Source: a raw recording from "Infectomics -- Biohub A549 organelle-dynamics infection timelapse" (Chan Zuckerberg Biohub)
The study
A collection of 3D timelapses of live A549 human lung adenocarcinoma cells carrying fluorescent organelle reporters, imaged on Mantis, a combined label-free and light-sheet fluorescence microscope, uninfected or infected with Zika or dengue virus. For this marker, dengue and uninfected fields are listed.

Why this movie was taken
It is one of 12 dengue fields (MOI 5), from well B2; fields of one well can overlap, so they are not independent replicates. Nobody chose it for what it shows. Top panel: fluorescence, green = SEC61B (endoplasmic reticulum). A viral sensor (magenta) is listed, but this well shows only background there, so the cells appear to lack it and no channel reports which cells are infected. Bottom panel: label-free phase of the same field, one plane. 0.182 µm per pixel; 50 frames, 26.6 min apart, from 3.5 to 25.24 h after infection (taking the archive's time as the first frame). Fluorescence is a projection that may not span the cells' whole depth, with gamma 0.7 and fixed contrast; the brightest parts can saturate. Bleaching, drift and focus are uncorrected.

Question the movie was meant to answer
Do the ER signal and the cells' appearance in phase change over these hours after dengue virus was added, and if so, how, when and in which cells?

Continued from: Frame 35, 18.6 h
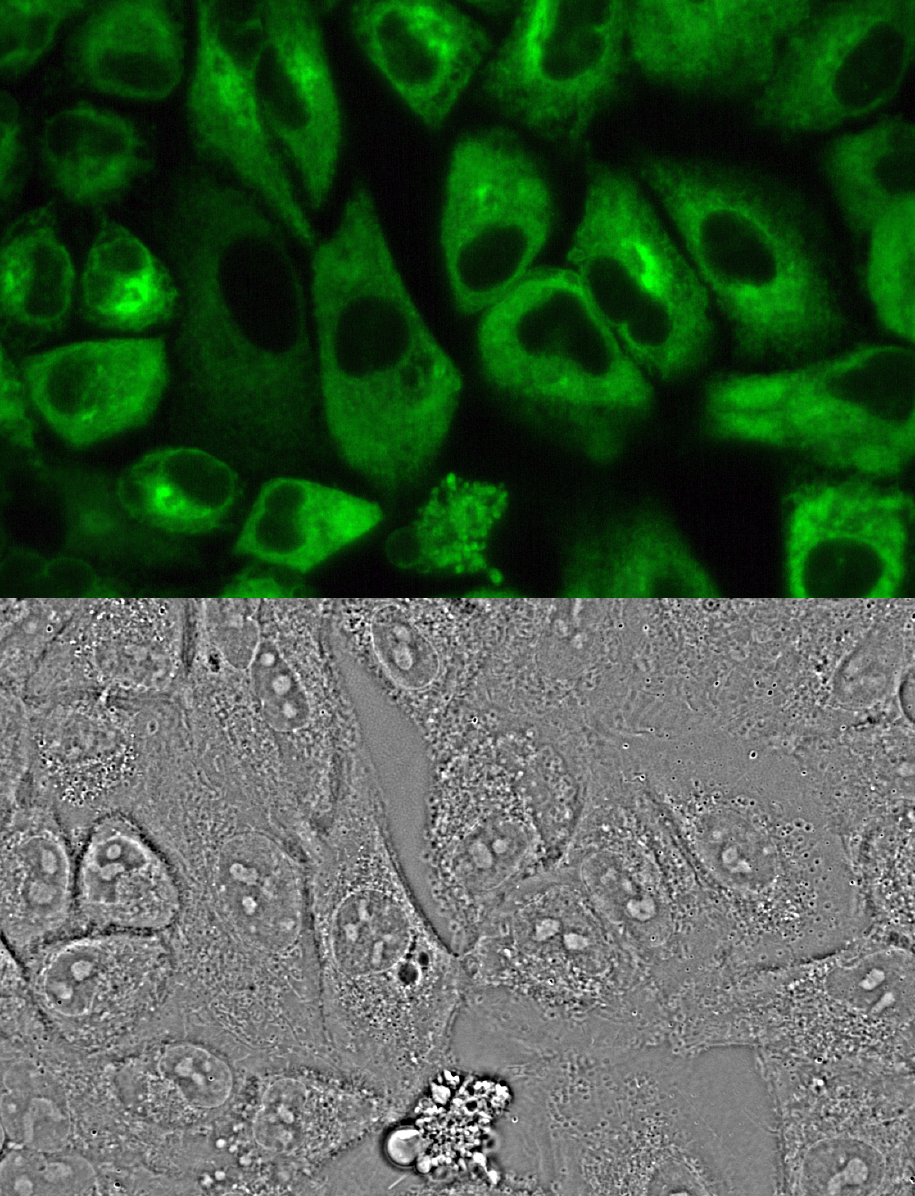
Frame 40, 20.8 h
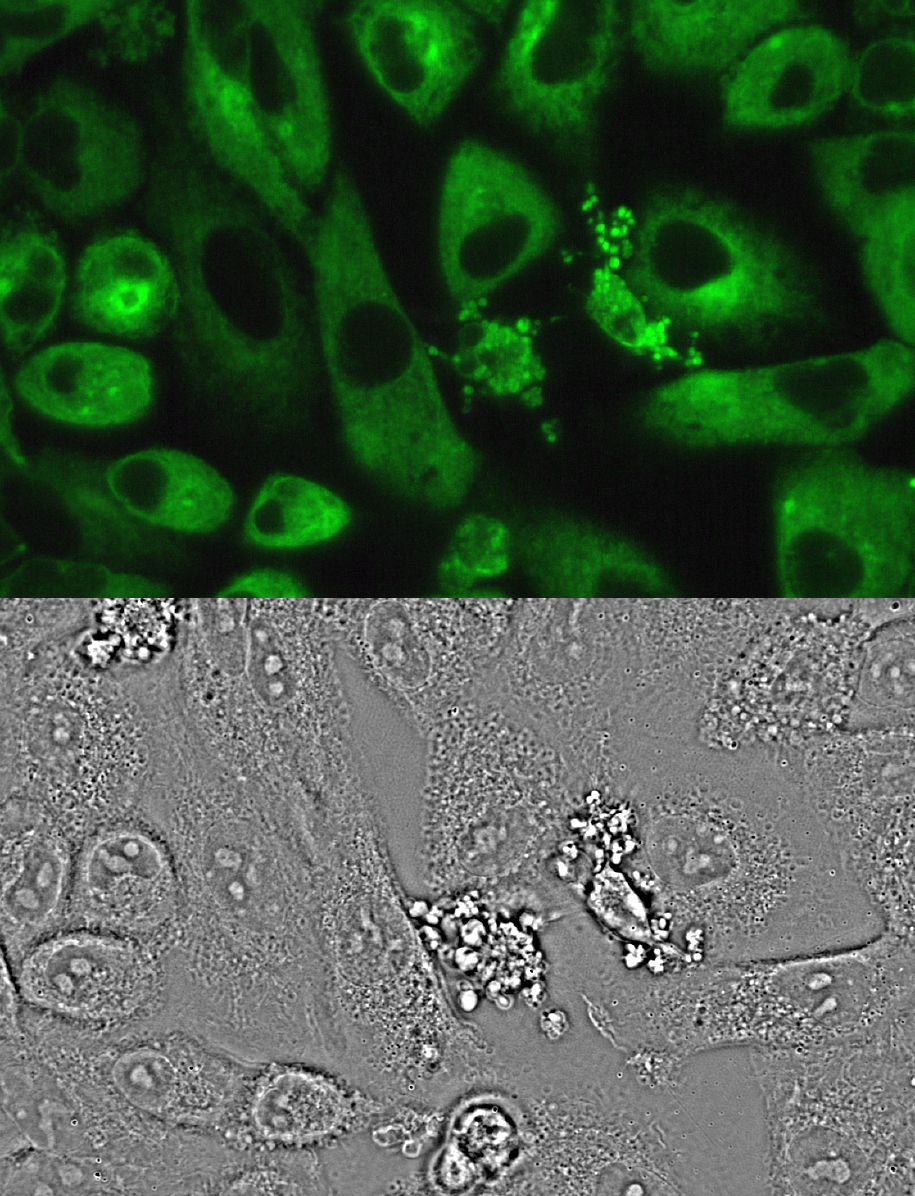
Cell death is spreading: both cells of the central pair and one at the upper left now collapse, probably by apoptosis. The pair's right cell regathers SEC61B into a bright juxtanuclear mass by 19.5 h, then by 19.9 h has detached and blebbed, its ER pushed into globules. The left cell, with mostly diffuse ER, shrinks by 19.9 h and blebs by 20.4 h. The upper-left cell, also with diffuse ER, is a daughter of the 18.1 h division and blebs by 19.9 h, under 2 h after dividing. Dense ER is therefore not a prerequisite. Each collapse takes roughly one frame interval, as expected once caspases unleash actomyosin contraction.

Four deaths within about three hours, after none earlier, fit dengue cytotoxicity better than a single death did. Cells in two uninfected fields on the same schedule show no such collapse, so phototoxicity alone is unlikely, though a difference between wells or signals from dying neighbours remain possible. The first dead cell now forms rounded, swollen bodies, suggesting secondary necrosis.

The neighbour right of the pair gathers ER beside its indented nucleus, while an upper-right cell contracts and becomes granular, its fate unclear. The kite-shaped cell's vacuoles shrink again, supporting reversibility.

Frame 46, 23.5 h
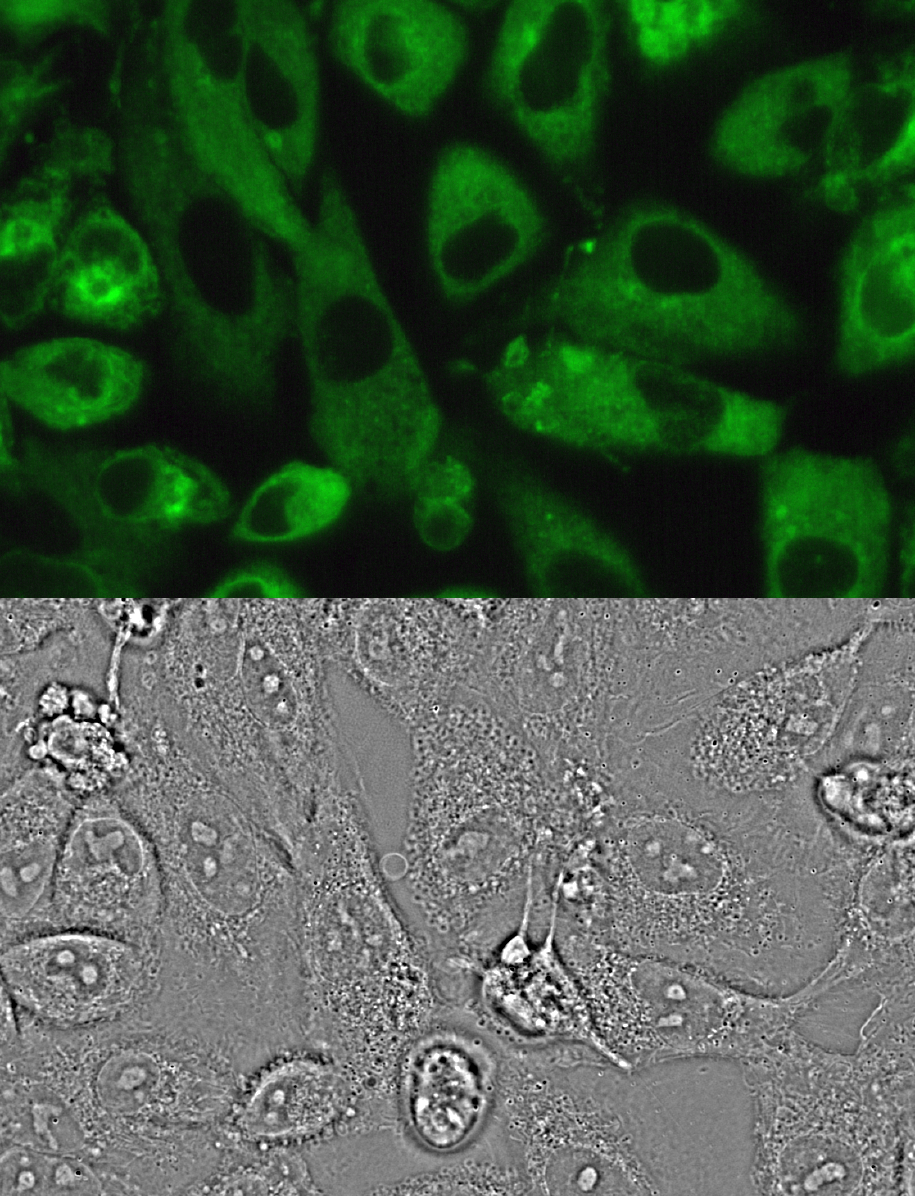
Cell death continues, while survivors close in on the central pair's remains. A cell at the right edge is a blebbing mass by 21.7 h and a swollen, rounded body by 22.6 h. The dim upper-left cell collapses by 23.0 h; it is the second daughter of the 18.1 h division, so both sisters have died, about 3 h apart and without dense ER. Six deaths since 17.7 h strengthen the case for dengue cytotoxicity. Uninfected fields on the same schedule show none, which argues against phototoxicity alone, but nothing here marks which cells are infected.

The pair's right corpse loses its main body by 22.1 h. The left is drawn into a tethered triangle, probably by adhesions or moving neighbours rather than recovery, and its SEC61B globules give way to dimmer rings, as membranes probably swell and degrade. The elongated neighbour reaches it by 22.6 h; rings overlying that cell could be engulfed or merely on top.

The right neighbour disperses its dense ER by 23.0 h and spreads toward the gap, another reversal, whereas a lower-left daughter regathers juxtanuclear ER from 22.1 h. The granular upper-right cell is still spread, with nucleoli, at 23.5 h.

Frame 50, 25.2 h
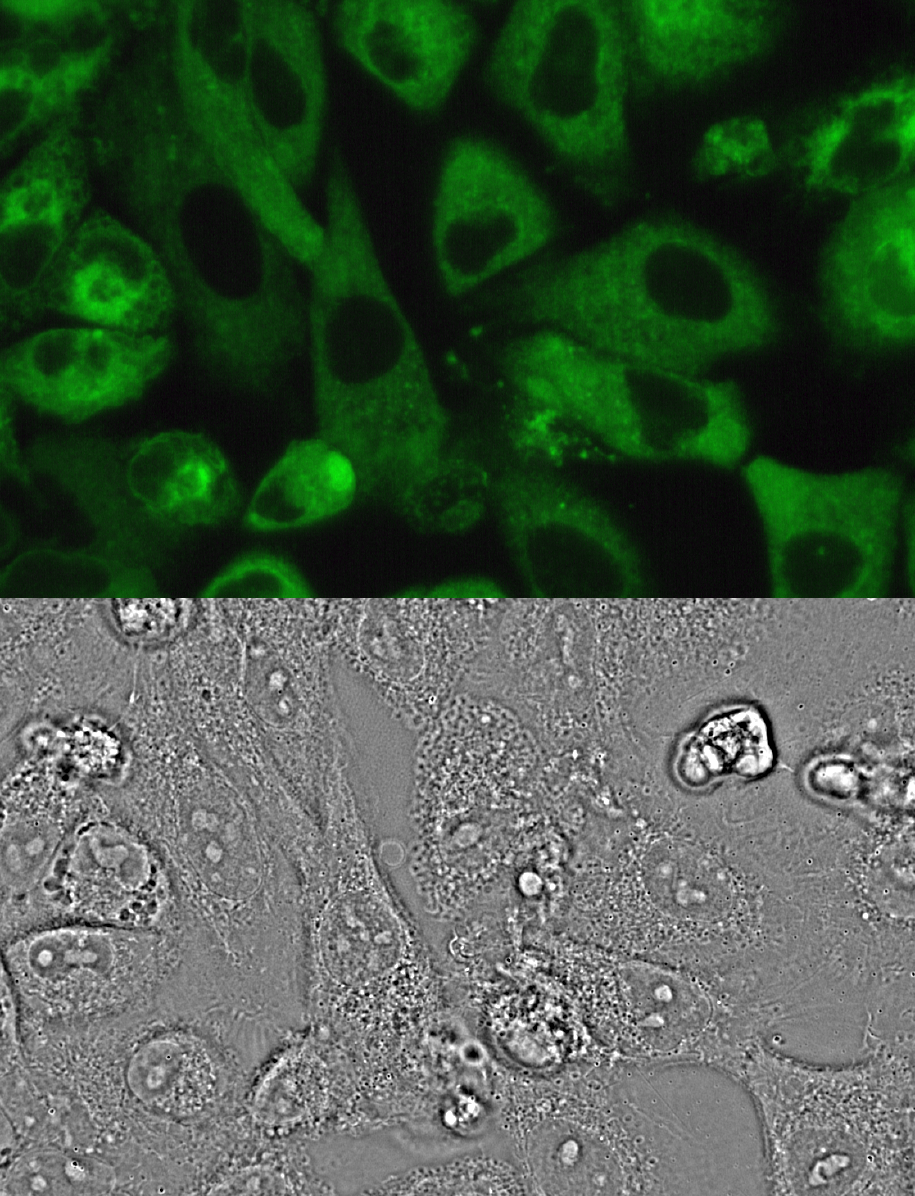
A seventh cell dies, and again without a sustained ER warning. The granular upper-right cell, probably a daughter of the 14.1 h division there, is spread with mostly diffuse SEC61B at 23.5 h, but is a blebbing ball by 23.9 h, its ER broken into globules. Its small blebs give way to larger bodies by 24.8 h, consistent with apoptosis and later membrane failure.

The older corpses degrade. The one beside the lower daughters breaks into small remnants by 25.2 h, leaving faint SEC61B rings. The pair's left corpse has lost most of its tethers by 24.8 h and overlaps the end of the elongated neighbour. Its puncta sit at the edge of that cell's intact ER, so attachment to the surface is at least as likely as engulfment.

A left-hand daughter of the 16.8 h division still holds a dense, ring-like juxtanuclear ER mass, and phase-dark vacuoles appear around its periphery from 24.8 h, clear at 25.2 h; its fate is unclear. Its persistence makes it the field's best candidate for dengue remodelling. Most survivors keep diffuse ER, so the clearest late change is death. Uninfected fields on the same schedule show no such deaths, so it is probably at least partly dengue-driven, but without an infection marker here no single death can be assigned.

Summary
SEC61B marks ER membrane, which dengue is known to use for translation, replication and virion assembly. From 3.5 to about 16 h these A549 cells mainly spread, ruffled and divided, with daughter pairs appearing at about 11.9, 14.1 (two), 16.8 and 18.1 h. Some cells gathered ER beside the nucleus. The central pair did so most clearly from 10.6–11.9 h, then dispersed it at 14.6–16.4 h, and the right cell regathered it. Most of these masses came and went within hours, but one daughter of the 16.8 h division held hers from about 17.3 h to the end.

From 17.7 h cells began to die. Seven collapsed by 23.9 h, each within about one frame interval, blebbing and breaking their ER into globules, most likely by apoptosis. Two were sisters from the 18.1 h division, dying at 19.9 and 23.0 h. Corpses later swelled or fragmented, suggesting secondary necrosis. Survivors moved toward the central pair's remains, and most kept diffuse ER with visible nucleoli to 25.2 h.

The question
The movie answers this partly, and other fields of the experiment help. Phase shows spreading and division first, then seven deaths between 17.7 and 23.9 h in scattered cells, including both of the central pair (19.9–20.4 h). Two uninfected fields of one well, on the same schedule, show no new deaths, while three other dengue fields do, so the late death is probably dengue-driven rather than phototoxic. Cells died with or without dense ER.

SEC61B shows local, mostly reversible condensation. Compact dense ER rises from about 0.1% of cell area before 7 h to 1.0–1.4% at about 14–22 h. It also rises in a second field of this well, but mostly stays below 0.5% in the uninfected fields, where it includes recent daughters. Dengue concentrates ER near the nucleus in other work [PMC10754076], so a link is plausible. Against it, a dengue field of another well, where a viral sensor fills most nuclei, shows almost none. Overall dimming, about 46% here, is largely not viral, because uninfected cells dim by 35–38%. The 16.8 h daughter with lasting juxtanuclear ER, vacuolated at the end, is the best single candidate for remodelling, though recent division weakens it. No channel here shows which cells were infected.

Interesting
1. Juxtanuclear ER condenses and disperses over hours, including in recent daughters. It could reflect Golgi-side polarity, changing cell thickness or viral ER clustering, which in other work needs neither microtubules nor actin [PMC10754076]. I am confident it is mostly reversible, but unsure of the cause. Volumetric imaging with a Golgi marker, an infection reporter and dengue NS3 or dsRNA staining, in infected and uninfected cells matched for time since division, would separate these.

2. Clusters of coarse, dark-cored granules, prominent at 3.5–8.8 h, become sparser: counts fall by about 60% by 25.2 h. Uninfected fields lose about 40–65%, so this needs no virus. If they are lipid droplets, ordinary lipid use after plating or feeding, or dilution by division, is more likely than dengue-induced lipophagy, which is known from other work [PMC3185800]. BODIPY with lysosome markers would test what they are.

3. One cell held vacuoles of about 2.5 µm at 3.5–3.9 h, shrank them, grew SEC61B-excluding ones up to about 4.5 µm by 9.7 h and shrank those by 11.5 h; probably the same cell repeated this, to about 3 µm, around 18–21 h. Ruffling suggests macropinocytosis. The cycle began too early to suggest dengue. I am fairly sure of the first recoveries, less sure of the vacuoles' origin. Fluid-phase dextran, endosome markers and EIPA or PIKfyve inhibitors would test it.

